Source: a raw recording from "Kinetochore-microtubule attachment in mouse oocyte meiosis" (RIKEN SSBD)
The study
The authors ask how the stability of attachments between kinetochores and spindle microtubules is controlled over time and space during meiosis I in mouse oocytes, looking at kinases, phosphatases and kinetochore proteins.

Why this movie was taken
It is one of a set of oocytes expressing mEGFP-BubR1 (a kinetochore protein), either wild type or a mutant the archive calls 3A. Which one this oocyte had is not recorded; the file name says "BubR1-CAD", which is not explained. Left: fluorescence, green mEGFP-BubR1, magenta H2B-mCherry (chromosomes), maximum projection of 17 confocal planes 1.5 µm apart, so depth is lost. Right: transmitted light, middle plane only. Field 30 µm, 0.068 µm per pixel. 65 frames about 15 min apart, 0 to 958.5 min; the meiotic stage at time 0 is not recorded. Twelve frames are missing and black. Jumps of the whole field are probably microscope re-centring. Images are smoothed, gamma 0.8, with one contrast per channel fixed for this movie; a weak channel may be mostly background, and bleaching is uncorrected. It was not chosen for what it shows and may be uneventful.

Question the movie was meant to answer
Where is the BubR1 signal relative to the chromosomes, and how do both change over time?

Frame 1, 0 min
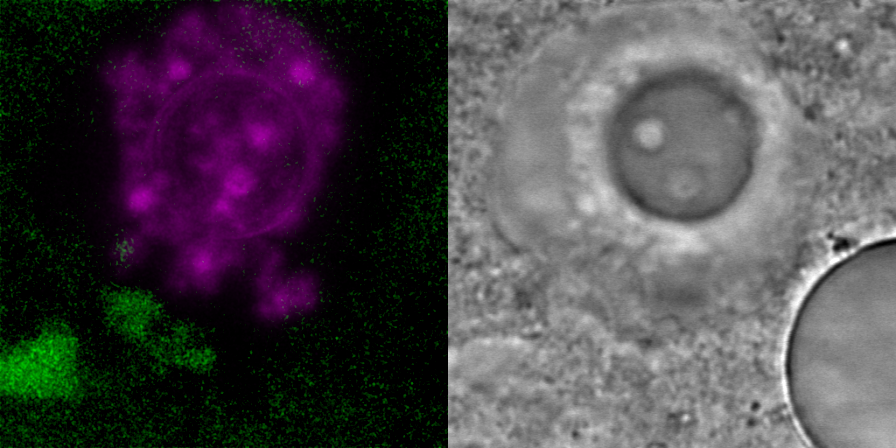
This is a fully grown mouse oocyte still in prophase I arrest, before germinal vesicle breakdown. Transmitted light shows its nucleus, the germinal vesicle, about 20 µm across, with a dense round nucleolus of roughly 10 µm inside. H2B-mCherry marks uncondensed chromatin filling much of the nucleus. It draws a thin rim around the nucleolus and brightens in patches that are probably chromocentres, where pericentromeric heterochromatin clusters. The large smooth sphere in the cytoplasm is probably an oil droplet left by microinjection.

When arrest ends, Cdk1 activity normally dissolves the envelope, the bivalents condense, and a spindle assembles without centrosomes. Attachments then stabilise over hours before homologues separate and a polar body forms. BubR1 gathers on kinetochores; in other work it recruits the phosphatase PP2A-B56, which counters Aurora kinases and stabilises microtubule attachment. The 3A mutant probably disrupts that recruitment through altered phosphorylation sites, but this oocyte's version is unknown.

For now mEGFP-BubR1 forms no discrete spots on the chromatin, consistent with kinetochores not yet being assembled for attachment. Its channel shows only faint speckle and diffuse cytoplasmic patches outside the nucleus, which could be reporter protein or autofluorescence.

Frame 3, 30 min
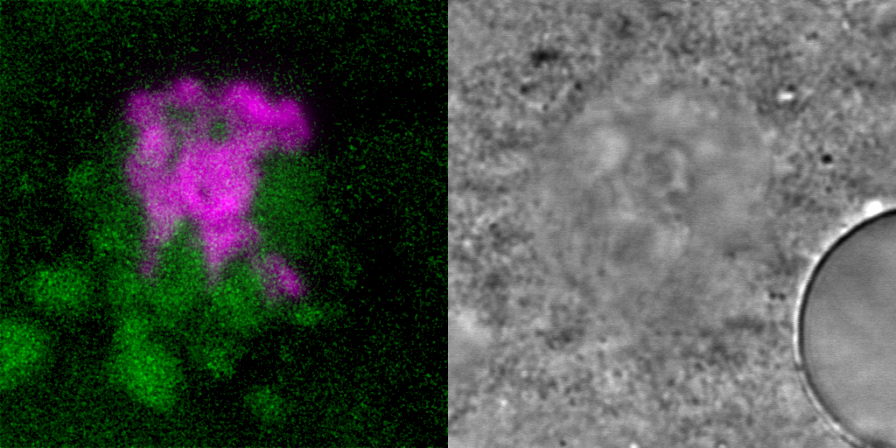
The oocyte has left prophase arrest and broken down its germinal vesicle, so the chromosomes are now open to the cytoplasm. At 15 min the envelope was still a clear boundary, but the nucleolus already had a scalloped outline. By 30 min both are gone, leaving only a smooth area that granular organelles have not yet filled. Rising Cdk1 activity probably drives this, by phosphorylating lamins, nuclear pore proteins and nucleolar components.

The chromatin condenses and gathers at the same time: H2B-mCherry contracts from roughly 16 by 21 µm to about 12 by 15 µm and brightens as histones concentrate. Individual bivalents cannot yet be separated in this projection.

Diffuse signal in the mEGFP-BubR1 channel now lies against the chromatin, in space the nucleus occupied. This fits cytoplasmic reporter gaining access, although the larger patches could still be autofluorescent organelles. Faint grain overlaps the chromatin, but no discrete spots mark kinetochores, so BubR1 loading is not yet detectable.

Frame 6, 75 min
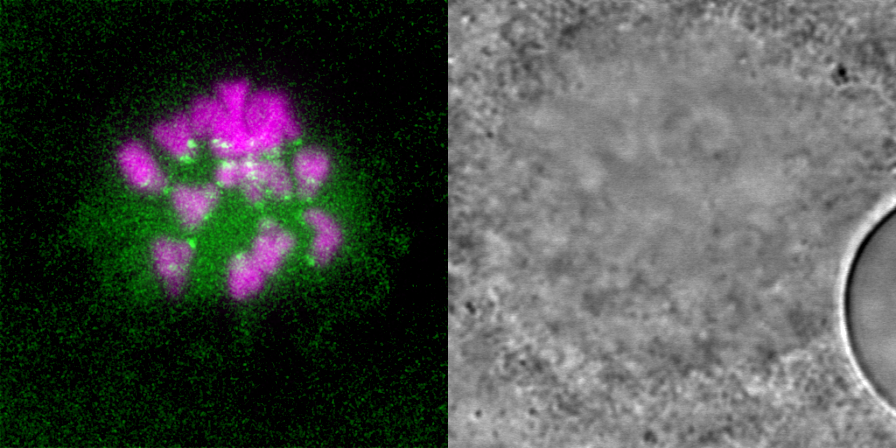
The kinetochores are now loading BubR1 while the bivalents separate. Small mEGFP-BubR1 spots first appear on the chromatin at 45 min. At 60 min they are brighter but partly merged, perhaps because centromeres are still grouped from the former chromocentres. By 75 min many are discrete, mostly at chromosome edges facing the middle of the group. Strong BubR1 is expected where kinetochores lack stable microtubule attachment, but attachment itself is not visible here.

Condensation resolves several compact chromosome bodies, although the upper group remains merged in projection. After tightening, the set opens between 60 and 75 min from about 12 to 15 µm across, around a chromosome-poor centre. A growing microtubule ball probably pushes the arms outward, as described in other mouse oocytes.

Diffuse BubR1 fills this centre and surrounds the chromosomes, within a granule-poor zone, suggesting enrichment in the forming spindle region. The outlying patches fade over the same period, which makes dispersing reporter more plausible, though autofluorescent organelles could also have moved away.

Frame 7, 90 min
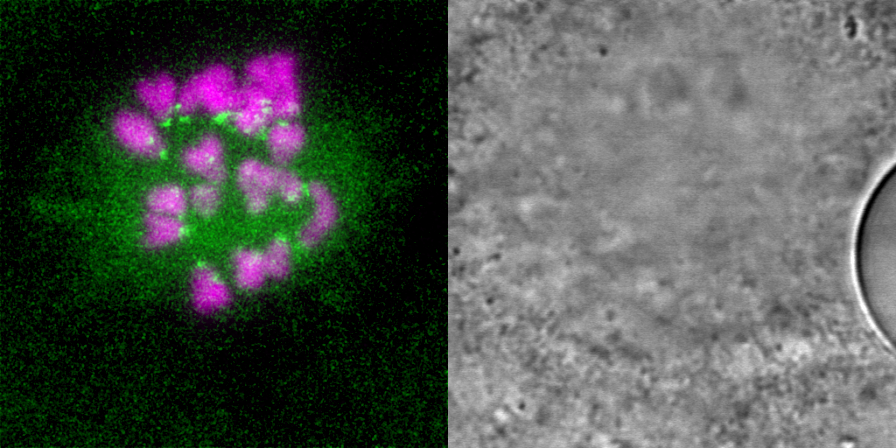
The bivalents are individualising and moving outward over the surface of what is probably a growing microtubule ball. The H2B-mCherry group lengthens from about 15 to 18 µm along one axis while its width stays near 15 µm, and the upper mass that was merged at 75 min now divides into several bodies. Not all of the expected 20 bivalents can be separated. Those seen over the middle may lie on the near or far face of the ball, since depth is lost.

The kinetochores keep their BubR1, and the orientation is clearer: most peripheral bivalents carry spots on their inner edge, some just beyond the chromatin, with arms outward. Mouse chromosomes have centromeres near one end, so this fits kinetochores held toward microtubules inside while the arms are pushed out. It resembles the early prometaphase arrangement in other mouse oocytes. Lateral contacts are likely, but stable end-on attachment cannot be judged. Diffuse BubR1 still fills the centre, and no bipolar axis or plate is evident.

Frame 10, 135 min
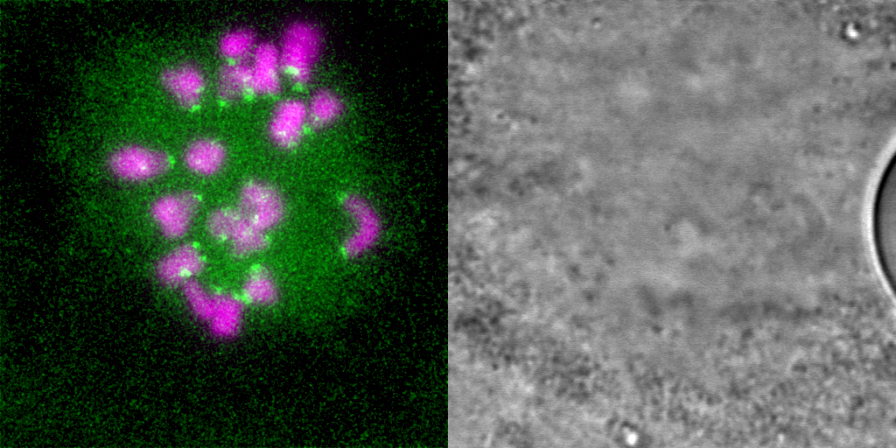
The bivalents keep spreading over what is probably a swelling microtubule ball. The H2B-mCherry group grows from about 18 by 15 µm to 21 by 18 µm, lengthening first and widening mainly after 105 min, and the crowded upper mass breaks into separate bodies. The diffuse BubR1 zone and the granule-poor cytoplasm expand with it, so the spindle region itself is probably enlarging.

One bowed bivalent shows its architecture clearly: BubR1 marks both tips, which point inward while the middle bulges out. The tips are probably the two homologues' centromere ends, joined through a chiasma between them. They lie about 4.2 µm apart at 105 min and 3.5 µm at 135 min, so opposing poles are not stretching this bivalent; the small approach could be tilting.

Kinetochores elsewhere also keep BubR1, and merged patches resolve into discrete spots as their bivalents part. This fits prometaphase before most attachments are stable. The chromosomes form no plate, and no spindle axis can be identified.

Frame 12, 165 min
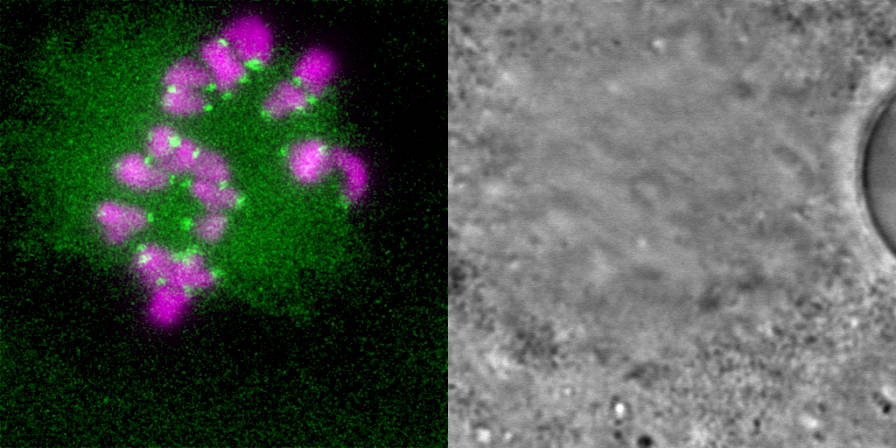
The bivalents have probably moved from spreading outward to rearranging over the spindle surface. The H2B-mCherry group still spans about 21 by 18 µm, but bodies that lay over the middle at 135 min shift sideways by 165 min and join their neighbours in a curved row, clearing a wide stretch of the diffuse BubR1 zone. That zone now reaches beyond the chromosomes on two opposite flanks, with bivalents mostly between.

In other mouse oocytes, the microtubule ball elongates into a bipolar spindle as chromosomes form a ring-like prometaphase belt around its equator. This may be an early, tilted view of that step, but a rotating ball could look similar in projection, and no poles are marked.

Kinetochores keep bright BubR1, many still on inward-facing chromosome edges, so there is no sign yet of the loss expected as attachments stabilise. The bowed bivalent still shows no stretching at 150 min; by 165 min a neighbour lies against one end, so its two tips can no longer be measured.

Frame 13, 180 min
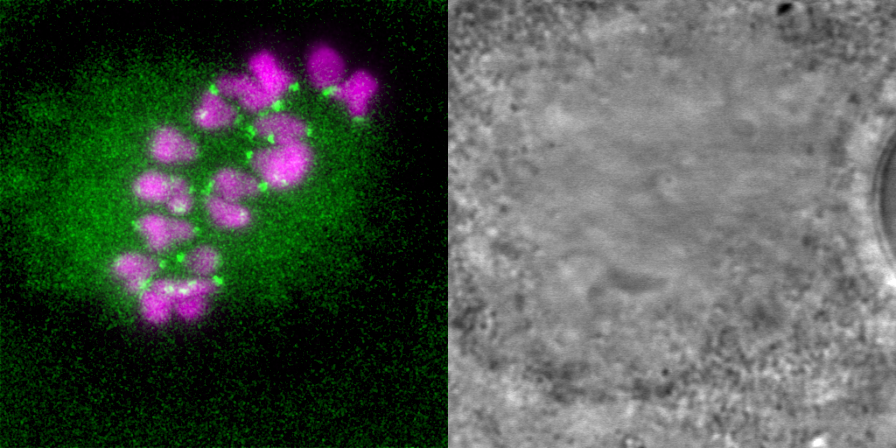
The bivalents are probably gathering into a tilted prometaphase belt around an elongating spindle. The H2B-mCherry group changes from a loose scatter to an elongated loop of two rows. Its long axis stays near 22 µm, while its width falls from roughly 15 to 11 µm. The isolated bodies on one flank are gone and that side is clear, although 15 min gaps prevent tracing each one into the belt. Diffuse BubR1 now lies on both sides of the loop, as expected if the poles form there. This strengthens the earlier belt reading, but some narrowing could still come from rotation in projection.

The kinetochores keep bright BubR1, with many spots in the gap between rows, consistent with facing the spindle interior. One bivalent lower in the belt carries spots at opposite ends, about 4 µm apart, possibly an early bi-oriented arrangement. Most show no common alignment, so stable attachment cannot be inferred and no tight plate has formed.

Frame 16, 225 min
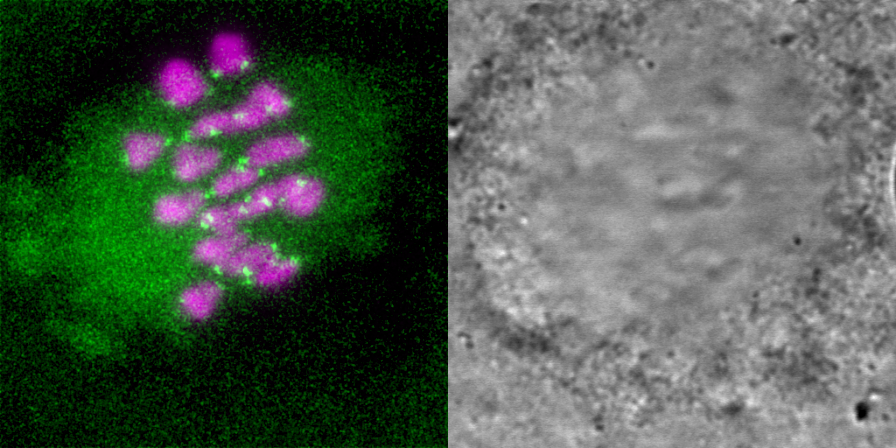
The bivalents are probably bi-orienting: opposing forces now seem to turn and stretch them along a common spindle axis. At 195 min the belt is still long, about 24 µm, with compact bodies at mixed angles. By 225 min it has shortened to about 20 µm, and several central bivalents are slim rods lying nearly parallel, across the belt and toward the two flanking zones of diffuse BubR1. At least two carry BubR1 near opposite ends, about 4 µm apart, as expected if homologous kinetochores face opposite poles. Rotation alone would not easily explain the slimmer shapes, although the longest rods are probably overlapping bivalents.

Alignment is incomplete. Rods remain staggered along the axis, and rounder bodies persist at the belt's ends and flanks, either unstretched or seen end-on. Kinetochores still hold nearly as much BubR1 as at 195 min: there are about as many strong spots, and the brightest are less than a tenth dimmer. Early stretching has therefore not yet displaced it.

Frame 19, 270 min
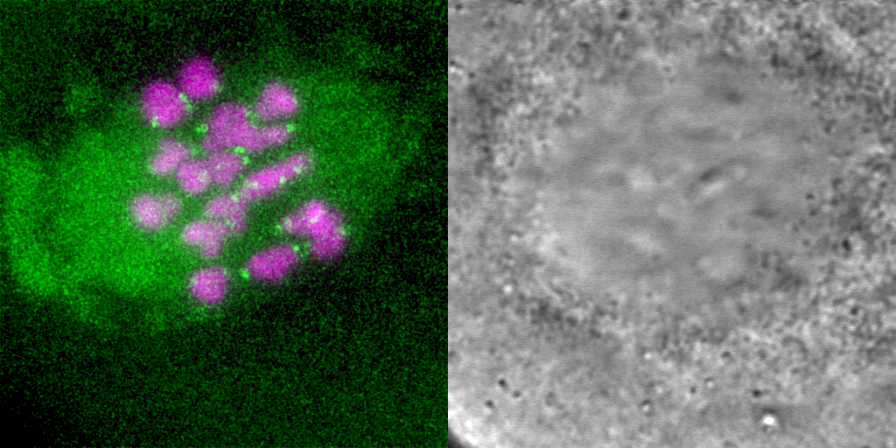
The bivalents are still being sorted, and the common alignment seen at 225 min has not matured into a metaphase plate. At 255 min two slim parallel rods remain near the middle of the belt. By 270 min only one is clear, about 5 µm long with several BubR1 spots, and most neighbours are rounder, paired or bent. The belt is shorter but no tighter, with bivalents staggered towards both flanks. Some bivalents have probably lost tension or turned, as in other mouse oocytes where wrong attachments are repeatedly released and remade, although an end-on view would also look round. The stretching noted earlier was therefore at most partial.

Fewer kinetochores now carry distinct BubR1, especially on one flank, while a few paired spots stay bright in gaps between bivalents. Diffuse BubR1 brightens over the same period, so bleaching alone poorly explains the loss. Uneven release as attachments form is plausible, but brighter surroundings could hide weak spots. A curved band beyond that flank also brightens, perhaps reporter or autofluorescent organelles around the spindle.

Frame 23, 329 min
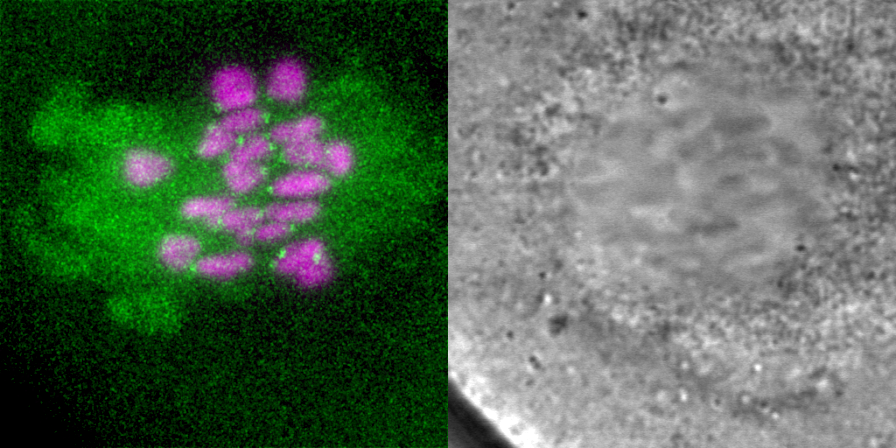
The bivalents have probably resumed bi-orienting, with more of them now stretched along one spindle axis than at 225 min. At 300 min most are still rounded or crowded. By 329 min at least five are slim rods, about 3 to 4 µm long, nearly parallel and pointing toward the flanking zones of diffuse BubR1. The belt's tilt has also changed, suggesting spindle rotation, but rotation alone would not easily explain the slimming.

Congression lags behind: rods stay staggered across about 10 µm, with no tight plate. One rounded bivalent touching its neighbours at 300 min now lies about 2 µm clear of them on one flank, perhaps drawn poleward by an uncorrected attachment.

Kinetochore BubR1 is weaker still, especially between 300 and 329 min, consistent with attachments forming. A rounded body at the belt's end keeps bright spots, but the displaced bivalent shows none clearly, so BubR1 does not simply report alignment here. The diffuse flank signal breaks into clumps, probably partly organelles around the spindle.

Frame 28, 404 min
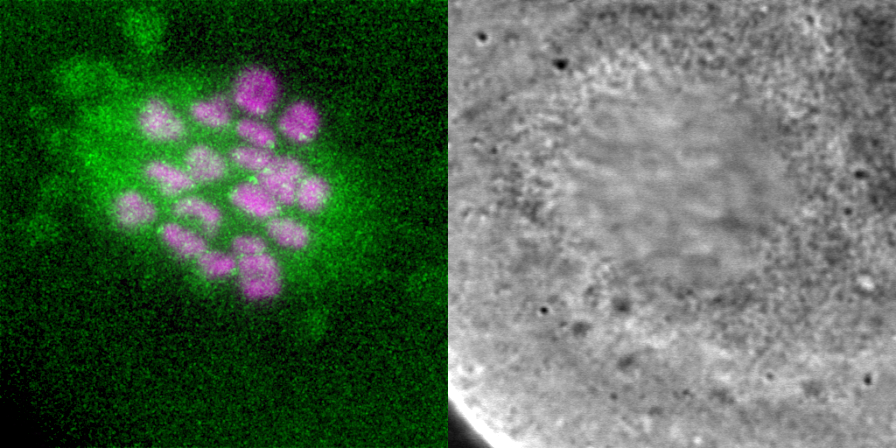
The oocyte is still in prometaphase: the bivalents hold a shared spindle axis but have not congressed into a plate. The bivalent displaced at 329 min moves inward and, by 359 min, touches or overlaps its neighbours. That fits release and remaking of a faulty attachment, though it stays at the flank and is separate again at 404 min. Excluding this mover, bivalents still spread over roughly 10 to 12 µm along the axis, in loose ranks.

The spindle probably rotates after 374 min, because the bivalents and flanking zones of diffuse BubR1 turn together by about 25 to 30°. Many rods that were slim at 359 min are shorter ovals by 404 min. Tension may have eased, but tilting out of the plane would foreshorten them too.

Kinetochore BubR1 fluctuates rather than falling steadily: small spots persist between bivalents through 389 min, then most are faint at 404 min. The large bivalents at one end stay round with little BubR1, so weak BubR1 still does not report alignment or stretching.

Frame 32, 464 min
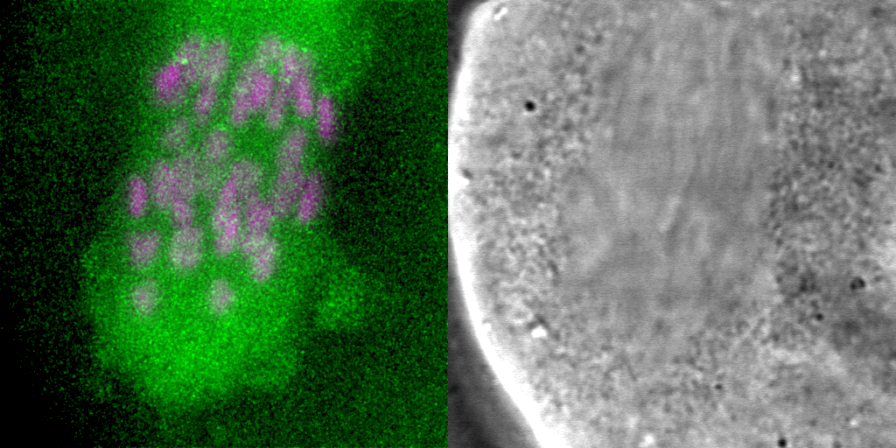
The oocyte has entered anaphase I without first forming a tight plate. At 434 min several bivalents lie parallel and stretched along the spindle axis, with rounder ones at the belt's edges. Thirty minutes later the chromosomes span about 20 µm along that axis, up from roughly 14 µm, in two groups separated by a thinner waist, with their centres about 7 µm apart. Some 20 separable bodies become at least 28, each with about half the H2B-mCherry of a bivalent, as expected if homologues have parted; intact bivalents scattered in a longer spindle would not halve. Separation is uneven: bodies lie in the waist, probably lagging homologues, and two lead well ahead toward one pole.

Kinetochore BubR1 does not fade smoothly beforehand. Bright spots rise from about 7 at 419 min to 17 at 434 min, many in a row across the middle of the spindle, although focus may contribute. By 464 min nearly all are gone, fitting checkpoint silencing. Diffuse BubR1 brightens modestly, so bleaching is not the cause, though it could hide weak spots. The spindle region elongates and now lies nearer the cortex, nearly parallel to it.

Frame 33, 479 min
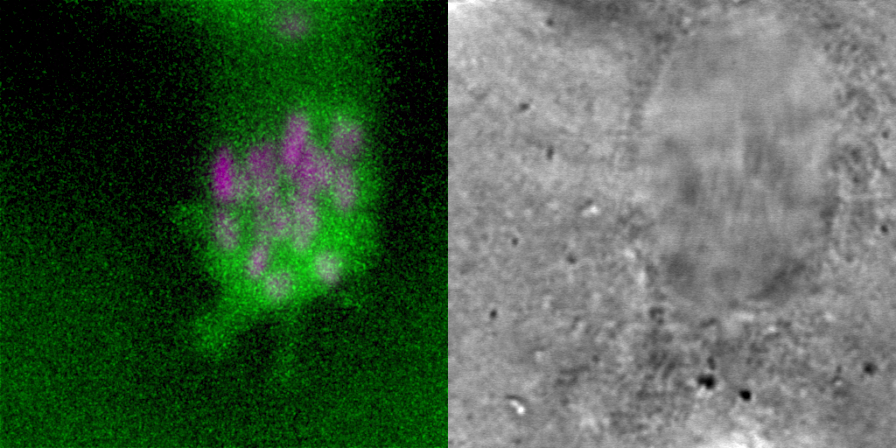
The oocyte is continuing to separate its homologues, and the imaged field now holds mainly one set. At 464 min both groups were in view; here H2B-mCherry in the field falls to about 40% of that amount, in one group about 13 µm along the spindle axis and 10 µm wide, made of small bodies like those at 464 min. Mere regrouping of all the bivalents would not remove half the chromatin. The other set has probably moved beyond the field, which has jumped so far that the clear cortical edge is no longer visible. A single faint body lies roughly 6 µm behind the group, on the side of the missing set, and may be a laggard or a trailing member of it.

The group is still loose, with bodies leading at its polar end, so the separated set has not yet compacted.

Kinetochores show no distinct BubR1 spots, matching 464 min, though the blur could hide weak ones. Diffuse BubR1 now concentrates around the polar side of this group and is dimmer between it and the isolated body, so reporter remains near chromosomes without resolvable kinetochore loading.

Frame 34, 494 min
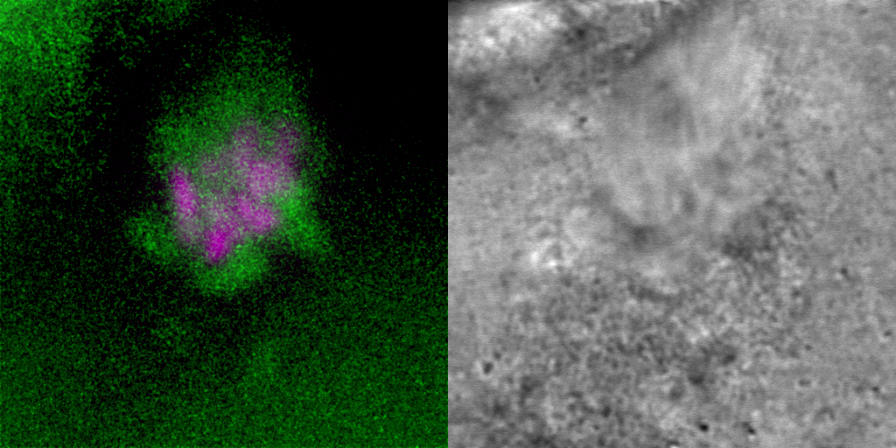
The retained homologues draw together into one compact set as anaphase I gives way to telophase. The H2B-mCherry mass shortens from about 13 to 9 µm along the spindle axis while staying about 9 to 10 µm wide, and the bodies that led at its polar end rejoin or overlap it. Its H2B-mCherry is only about a third of that before anaphase. Overlap, compaction and depth lower this estimate, but it fits one of two sets. The lone body behind the group is no longer visible.

A second reporter-bright zone now lies at the edge of the view, beyond a dark gap and a dark oblique boundary in transmitted light, and it contains a diffuse H2B-mCherry haze. This is probably the forming first polar body, with the departing set out of focus or just outside the field. Cytokinesis itself is not resolved, and another field jump and blur prevent tracing individual chromosomes.

Kinetochores still show no distinct BubR1 spots. Diffuse BubR1 around the set is dimmer, with clumps at its polar end and a broader zone on the other side. The dimming could reflect greater depth or poorer focus rather than loss of protein.

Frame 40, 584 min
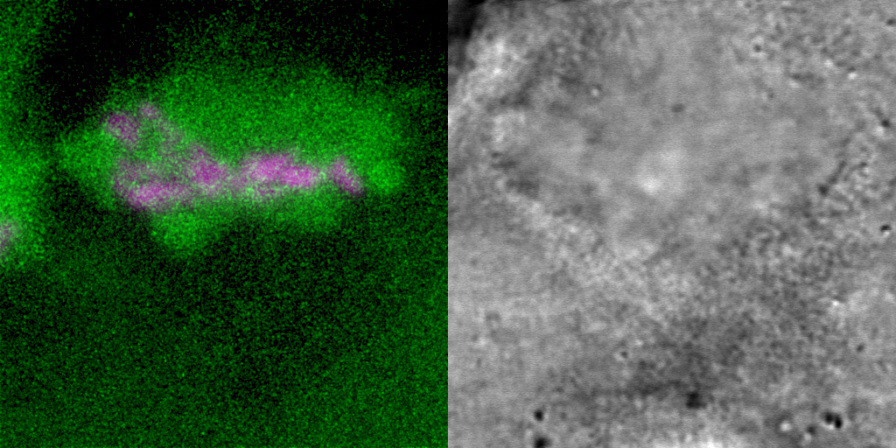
The oocyte has completed homologue separation and is probably beginning meiosis II, with its retained chromosomes entering a new spindle. By 509 min they form a compact horseshoe about 8 µm across around diffuse BubR1, a clustered set after anaphase I. They widen slowly to about 11 µm at 569 min, before opening abruptly into an uneven row about 17 µm long at 584 min. Separate bodies re-emerge, as expected if a reorganising spindle spreads them, although rotation could exaggerate the change. Throughout, this set holds only about a third to two fifths of the H2B-mCherry seen before anaphase, so it is not the whole complement reopening in an undivided spindle.

A second H2B-mCherry signal now lies in a bright neighbouring zone, beyond a dark gap. It is probably the first polar body, although cytokinesis itself was not seen.

Diffuse BubR1 changes from a zone mainly on the horseshoe's open side to a broader one along the row, and the granule-poor region widens with it. Kinetochores show no clear BubR1 spots, so renewed loading is not detectable.

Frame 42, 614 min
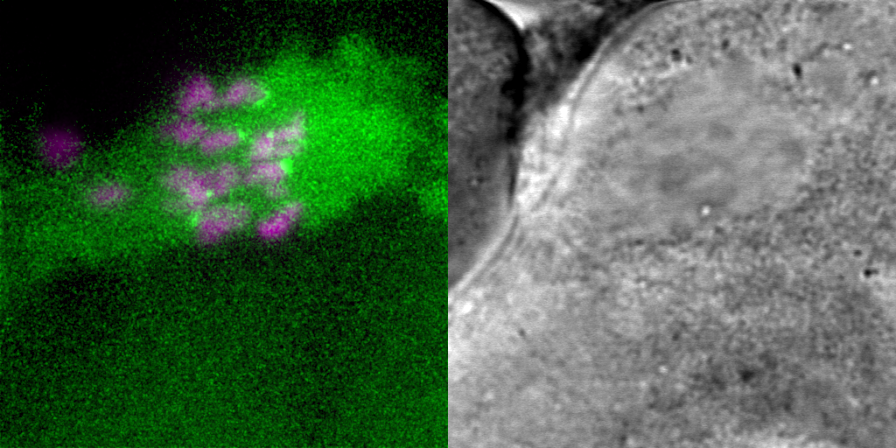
The oocyte is probably in prometaphase of meiosis II, with microtubules spreading its retained chromosomes through a new spindle. The uneven row at 584 min is now a cluster about 9 by 11 µm, containing roughly a dozen separable bodies. They are scattered with no plate, although a tilt of the spindle would also change the outline. Diffuse BubR1 brightens strongly on the flank away from the cortex, where an oval granule-poor zone suggests the spindle region.

A few kinetochores seem to carry BubR1 again, as small bright spots at chromosome edges. This fits renewed loading onto unattached or weakly attached kinetochores.

Transmitted light now shows a separate cell pressed against the oocyte cortex, which strengthens the polar-body reading and completed cytokinesis. One H2B-mCherry body overlaps that interface outside the diffuse BubR1 and may be polar-body chromatin. Another lies inside the cortex, clear of the cluster, perhaps an uncongressed or lagging chromosome.

